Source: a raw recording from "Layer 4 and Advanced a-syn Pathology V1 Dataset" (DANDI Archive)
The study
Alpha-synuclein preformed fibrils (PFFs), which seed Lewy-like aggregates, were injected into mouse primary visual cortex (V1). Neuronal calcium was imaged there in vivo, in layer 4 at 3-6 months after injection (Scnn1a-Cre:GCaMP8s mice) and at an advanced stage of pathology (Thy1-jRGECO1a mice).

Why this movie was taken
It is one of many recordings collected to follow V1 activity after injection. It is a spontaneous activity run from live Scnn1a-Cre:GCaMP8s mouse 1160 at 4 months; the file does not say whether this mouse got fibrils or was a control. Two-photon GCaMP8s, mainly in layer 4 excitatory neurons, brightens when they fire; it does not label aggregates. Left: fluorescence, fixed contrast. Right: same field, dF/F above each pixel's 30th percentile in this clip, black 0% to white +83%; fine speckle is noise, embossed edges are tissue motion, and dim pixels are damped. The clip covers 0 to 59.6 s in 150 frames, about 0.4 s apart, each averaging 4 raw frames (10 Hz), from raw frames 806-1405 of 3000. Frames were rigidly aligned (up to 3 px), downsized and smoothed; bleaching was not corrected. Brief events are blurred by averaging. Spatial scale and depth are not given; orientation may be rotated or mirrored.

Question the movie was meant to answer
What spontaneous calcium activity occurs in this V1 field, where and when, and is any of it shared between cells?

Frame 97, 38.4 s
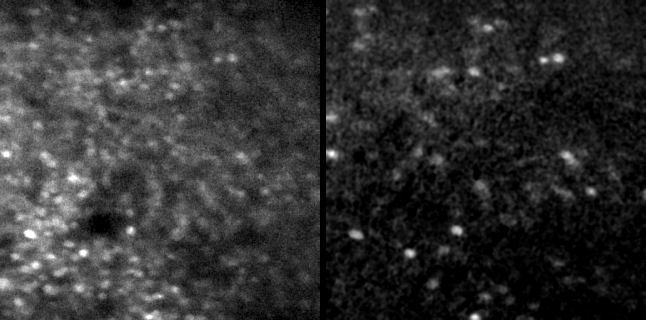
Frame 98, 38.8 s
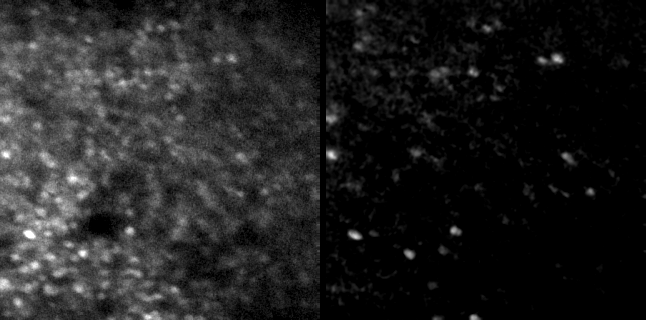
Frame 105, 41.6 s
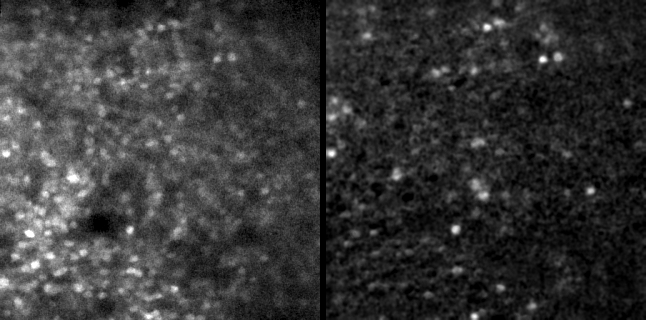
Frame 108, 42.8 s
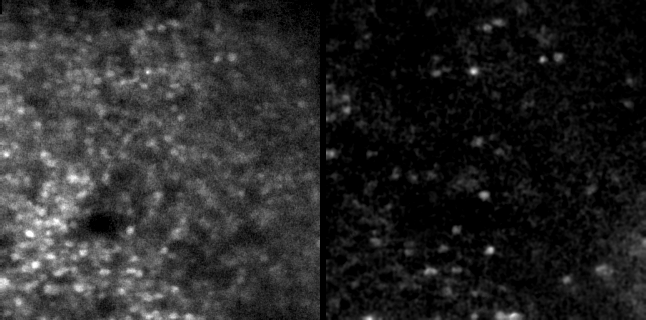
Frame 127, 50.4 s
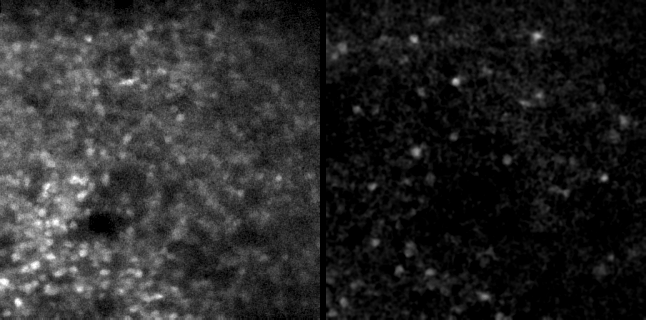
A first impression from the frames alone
Active neurons fall silent together, then a mostly different set starts within about 2 s. Seen: most somata raised at 42.4 s are near baseline by 44.0 s, and from 44.4 s activity is led by the lower part of the bright cluster. The notes' counts (18 of 20 cells lost more than half; 2 of 26 active afterwards) make this the strongest shared event, and it is a loss rather than a burst. Inference: withdrawal of a common drive, such as an arousal step, a gaze shift changing thalamic input, a lighting change or a wave of inhibition. A focus shift may add to it.

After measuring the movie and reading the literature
Active V1 neurons largely swap within 2-3 s
About 43 seconds into this clip, 24 to 33 of roughly 40 glowing neurons faded by more than half while a largely different set brightened, and similar swaps appear in all four other spontaneous clips opened, so this is probably ordinary switching of brain activity made more striking by a dimming of the whole picture, although a small shift of the imaged plane cannot be ruled out.

What could not be tested comes first. There is no z-stack, no raw frames and no pupil, running or light record, so a focus step is not excluded and the trigger is unknown.

Neurons in a resting cortex tend to fire in shifting groups. Near 43 s the active group does change: 33 of 42 active cells lost more than half their signal with local background subtracted, or 24 of 36 with a soma/surround ratio that cancels dimming. By 45.6-47.2 s four cells belonged to both sets, against 6.5 expected by chance. The pattern correlation lies below all 200 shuffles in both measures.

It is less a silence than a replacement. The whole field dimmed by 24%. Never-active somata fell to 0.85 and lost cells to 0.71, so about half of the visible drop is shared. In the ratio, mean activity dips for about one frame and recovers, though it sags again at frames 118-123. Falls and onsets are spread over frames 107-114.

Several measurements speak against a purely neural reading. Quiet texture is least like itself exactly here and does not fully recover. Quiet somata change contrast more than at 93% of times. The picture shifts sideways by one to two pixels. More cells than usual fall below their earlier minimum, and lost cells seldom return. Some plane shift, or a neuropil change, probably accompanies the event. On the other side, lost cells on average settle at their own floor, new cells rise and decay, and an equal one-frame dimming with movement at frame 98 left the pattern intact.

The event is common. In 4 of 4 other spontaneous movies, from three other mice and this one, a swap survives the ratio measure beyond all 200 shuffles; the grating run is weaker, with 3 of 200 shuffles as low. The clips are 60-s excerpts, so the true rate is unknown. Four-frame averaging blurs order but cannot make a change that lasts seconds; the percentile baseline did exaggerate the silence.

I put ordinary switching between active sets, exaggerated by dimming, at about 70%, and an axial step as main cause at about 25%. Withdrawal of a common drive is neither shown nor excluded. Spontaneous cortical patterns lasting up to tens of seconds and split by running state are already described (PMC11706777), as is paired inactivation and activation in V1 during gratings (PMC11015011). What is left is the preparation, not the phenomenon. No source paper was found, and a fibril effect cannot be tested because injection status is not stored.

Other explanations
1. Axial or tilt step as main cause (about 25%). For: all the 'against' items above, and dimming graded from top to bottom. It also gets some support elsewhere: quiet structure is at its movie low at the swap in rec_16239202 and at about the 5th percentile in rec_16239016, but only the 14th-16th in the other two; quiet-somata spread at the swap is in the top 4-32% of times. Neuropil activity could also do this, so these tests do not separate them. Against: median quiet-soma contrast is 1.02, lost cells on average not below their floor, new cells transient. No z-stack and no known z-step to calibrate sensitivity.
2. Laser, detector or room-light change alone (under 3%). For: vessel, surround and quiet somata all dim. Against: ratio-based swap; frame 98 dims without one.
3. Withdrawal of common drive or wave of inhibition as literally proposed (about 10%, can overlap with the best explanation). For: brief dip at frame 109, later sag to 0.048. Against: replacement begins as loss begins, mean activity recovers at once.
4. Coincidence of independent cells (under 3%): 0 of 200 shuffles in each of five spontaneous movies.
5. Fibril pathology: not testable; injection status is not stored.
6. Processing: averaging 4 raw frames blurs timing to 0.4 s, so order within a frame is unknown, but cannot create a change lasting seconds. The 30th-percentile baseline can exaggerate apparent silence under dimming, and did. Integer alignment leaves up to 0.5 px error; I re-registered below a pixel. The excerpt is 600 of 3000 raw frames, so rate and later return are unknown.

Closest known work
Nearest: PMC11706777 (Rastermap; passages opened). Spontaneous activity in mouse dorsal cortex, in darkness, runs through patterns lasting hundreds of ms to tens of seconds, roughly divided into running and sitting classes, with different groups at running start and end. Same: lasting active sets replaced by others. Differs: 34,086 neurons, behaviour filmed, mainly sensorimotor, not layer 4 GCaMP8s. Left as new: only the preparation and the sharpness measure.
PMC11015011 (passages opened): in V1 one set is inactivated as another activates, both peaking 400-450 ms after ensemble onset. Differs: shown for gratings; here no known stimulus and slower.
PMC8376248 (passages opened): spontaneous ensembles in visual cortex layer 2/3 over weeks; not the moment of switching.
PMC8643497 (passages opened): fibril-seeded mice, more spontaneous activity, pair correlations raised only with whisking, somatosensory layer 2/3; no set swap in the passages read.
PMC7318612 (passages opened): axial shifts of several microns during behaviour mimic activity in V1 boutons; the passage contrasts them with larger structures that change relatively little. A guide only, since cell scale is not recorded here.

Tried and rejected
Raw panel counts: rejected, the displayed dF/F is not corrected for field dimming. With local contrast, the lost fraction tracked dimming in every movie (r -0.36 to -0.55), so that measure is partly contaminated; the ratio measure was run in all six movies to replace it. Sharpness: uninformative. Unmasked image correlation: block boundary at 43 s, but active somata contribute, so quiet pixels were used. Border moves do not predict brightness steps (mean change 0.040 with, 0.038 without). Quiet-structure tests cannot separate focus from neuropil.

